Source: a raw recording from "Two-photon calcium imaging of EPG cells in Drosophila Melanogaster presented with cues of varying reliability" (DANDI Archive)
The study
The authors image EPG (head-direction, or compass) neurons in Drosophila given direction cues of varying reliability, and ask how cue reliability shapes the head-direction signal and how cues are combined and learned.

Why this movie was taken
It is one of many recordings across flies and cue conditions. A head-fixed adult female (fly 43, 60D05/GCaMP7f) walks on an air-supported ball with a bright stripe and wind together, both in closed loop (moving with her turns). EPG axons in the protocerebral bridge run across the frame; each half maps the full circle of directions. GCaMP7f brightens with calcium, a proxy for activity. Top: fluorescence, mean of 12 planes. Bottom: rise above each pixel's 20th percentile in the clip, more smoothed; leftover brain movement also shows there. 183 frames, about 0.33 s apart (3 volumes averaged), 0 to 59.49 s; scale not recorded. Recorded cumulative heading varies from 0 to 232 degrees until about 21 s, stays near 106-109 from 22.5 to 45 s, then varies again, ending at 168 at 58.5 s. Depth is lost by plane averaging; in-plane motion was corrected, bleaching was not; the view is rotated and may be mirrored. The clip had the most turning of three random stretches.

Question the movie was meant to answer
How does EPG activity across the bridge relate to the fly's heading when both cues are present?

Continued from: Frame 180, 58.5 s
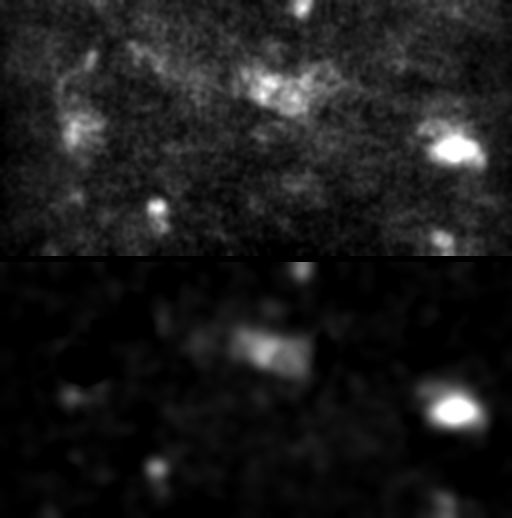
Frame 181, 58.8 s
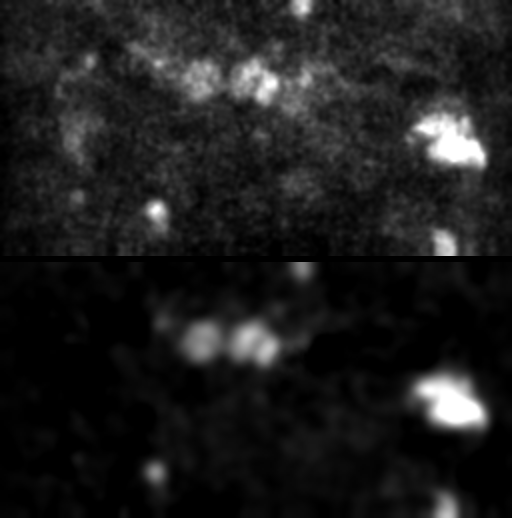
The compass bump keeps rotating forward, leaving the seam of the bridge map in another fast step. Within about 0.3 s, the inner EPG axons of the second half's lateral group rise to join the still strongly active far-lateral ones. In the first half, the patch beyond the midline switches on beside the innermost axons, the midline's trailing axons fall nearly silent, and the old lateral site loses its last rise above baseline. The same sites were recruited in this order at 15.7-18.0 s, which supports a repeatable map.

The shift is a little under one glomerulus, and the far-lateral signal that remains may be real overlap or slow GCaMP7f decay. A continuing turn relayed by PEN input would explain it. The bump now lies about 80 degrees past its pause position, more than the 60 predicted for the 168 degree reading at 58.5 s, so either the turn continued after that reading or the bump caught up and slightly overshot. One cell-like spot beneath the lateral group brightens but is also stretched in shape, so slight brain movement may explain it as well as activity in an EPG cell body would; its two neighbours are too faint to compare.

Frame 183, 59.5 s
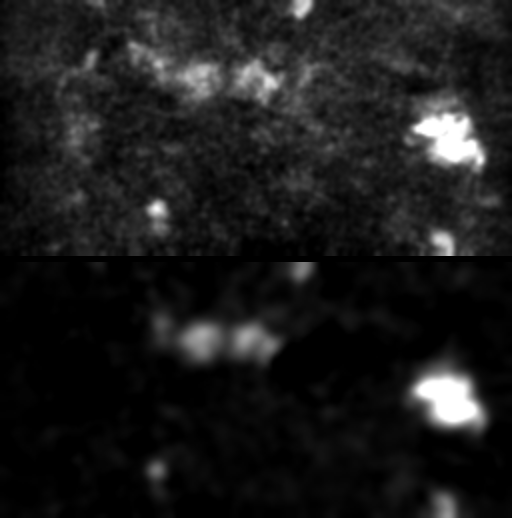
The compass bump keeps moving forward, but more slowly, advancing probably less than half a glomerulus. By 59.2 s the trailing edge of the midline group dims while the patch beyond it in the first half holds or gains slightly, and axons further out along that arm rise faintly. In the second half, inner lateral EPG axons fill in beside the far-lateral ones, whose outermost tip weakens; saturation hides their exact balance. Both copies therefore agree on direction.

A turn that is slowing, with less PEN drive, would explain this, though slow GCaMP7f decay could also produce some of the trailing dimming, and no heading reading covers these last frames. The midline group dims overall by 59.5 s and a cell-like spot changes shape, so slight brain movement may contribute. The bump is now where it was when heading read about 186 degrees at 16.5 s, so the same axons again stand for headings beyond 168. Across the clip the bump moved the same way as the fly in every large turn and kept close to one offset, as a heading-tracking compass should.

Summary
EPG neurons hold the fly's sense of direction as one activity bump around a ring, copied once into each half of the protocerebral bridge. From other work, recurrent excitation and inhibition sustain the bump, PEN input pushes it during turns (PMC5440168), and ring neurons carrying visual and wind signals anchor it (PMC9477501).

From 0 to 18 s the two copies travelled together in one direction, called forward here, with small reversals, as recorded heading rose from 0 to 232 degrees. They crossed the map's seam from about 11 to 16 s, when both lateral ends and the midline were active as neighbouring directions. From 19.3 s they slipped back to the seam, as heading fell to 103, and nearly settled by 24.5 s. While the fly held 109 degrees the bump stayed there, weakening to about a third by 30 s and remaining weak until it strengthened at 44.1-45.1 s. It moved backward off the seam by 48.7 s, swung forward by 52.6 s, moved partly back, and from 57.2 to 59.5 s crossed the seam forward again. Turns relayed through PEN neurons probably drove these shifts.

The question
With both cues present, EPG activity tracked heading. Bump position estimated along the bridge correlates with the 40 heading readings at about r = 0.96 (0.97 with the long pause left out), with a gain near 1.1 and an offset that scatters by about 17 degrees, less than half a glomerulus. In all 12 intervals in which heading changed by more than 15 degrees, the bump moved the same way. During the pause it wandered by only about 6 degrees. No lag is clear beyond a few tenths of a second.

Tracking was loosest at the start, when the bump shifted about 40 degrees while heading changed by 8, and at 49-51 s, when it overshot. Heading every 1.5 s cannot test the briefest slips, and position assumes evenly spaced glomeruli. In a wind-only recording from the same fly the bump also followed heading (r about 0.97), so this movie alone cannot show what the stripe adds.

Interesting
1. Bump strength followed turning. It fell to about a third when heading was steady, without losing its position, and began rising at 44.1 s, before recorded heading varied after 45 s. The same fly's wind-only recording shows a similar fall during a long stop, but another fly's two-cue recording shows only a slight one. Arousal or forward walking may set gain separately from direction. Confident of the change, since strength returned fully, which argues against bleaching; less so of the cause. Compare amplitude with forward speed and turning speed in many flies.

2. The stronger copy depended on where the bump was. The first half dominated near 0-11 and 39-50 degrees, the second near 168-232, whether the bump arrived by forward or backward turns. The wind-only recording of this fly shows a similar pattern at matching bridge positions. Glomeruli probably differ in expression or depth; a bias from turn direction is less likely. Moderate confidence; normalise each glomerulus to a reference protein.

3. Some cell-like spots changed separately from their neighbours, most clearly the middle spot at 18-19.6 s, so they may be EPG cell bodies. It stayed faint when the bump returned to nearby directions at 59 s, after two spots had faded by 55.6 s, so focus confuses the test. Low confidence; trace them anatomically and correlate each with every glomerulus.

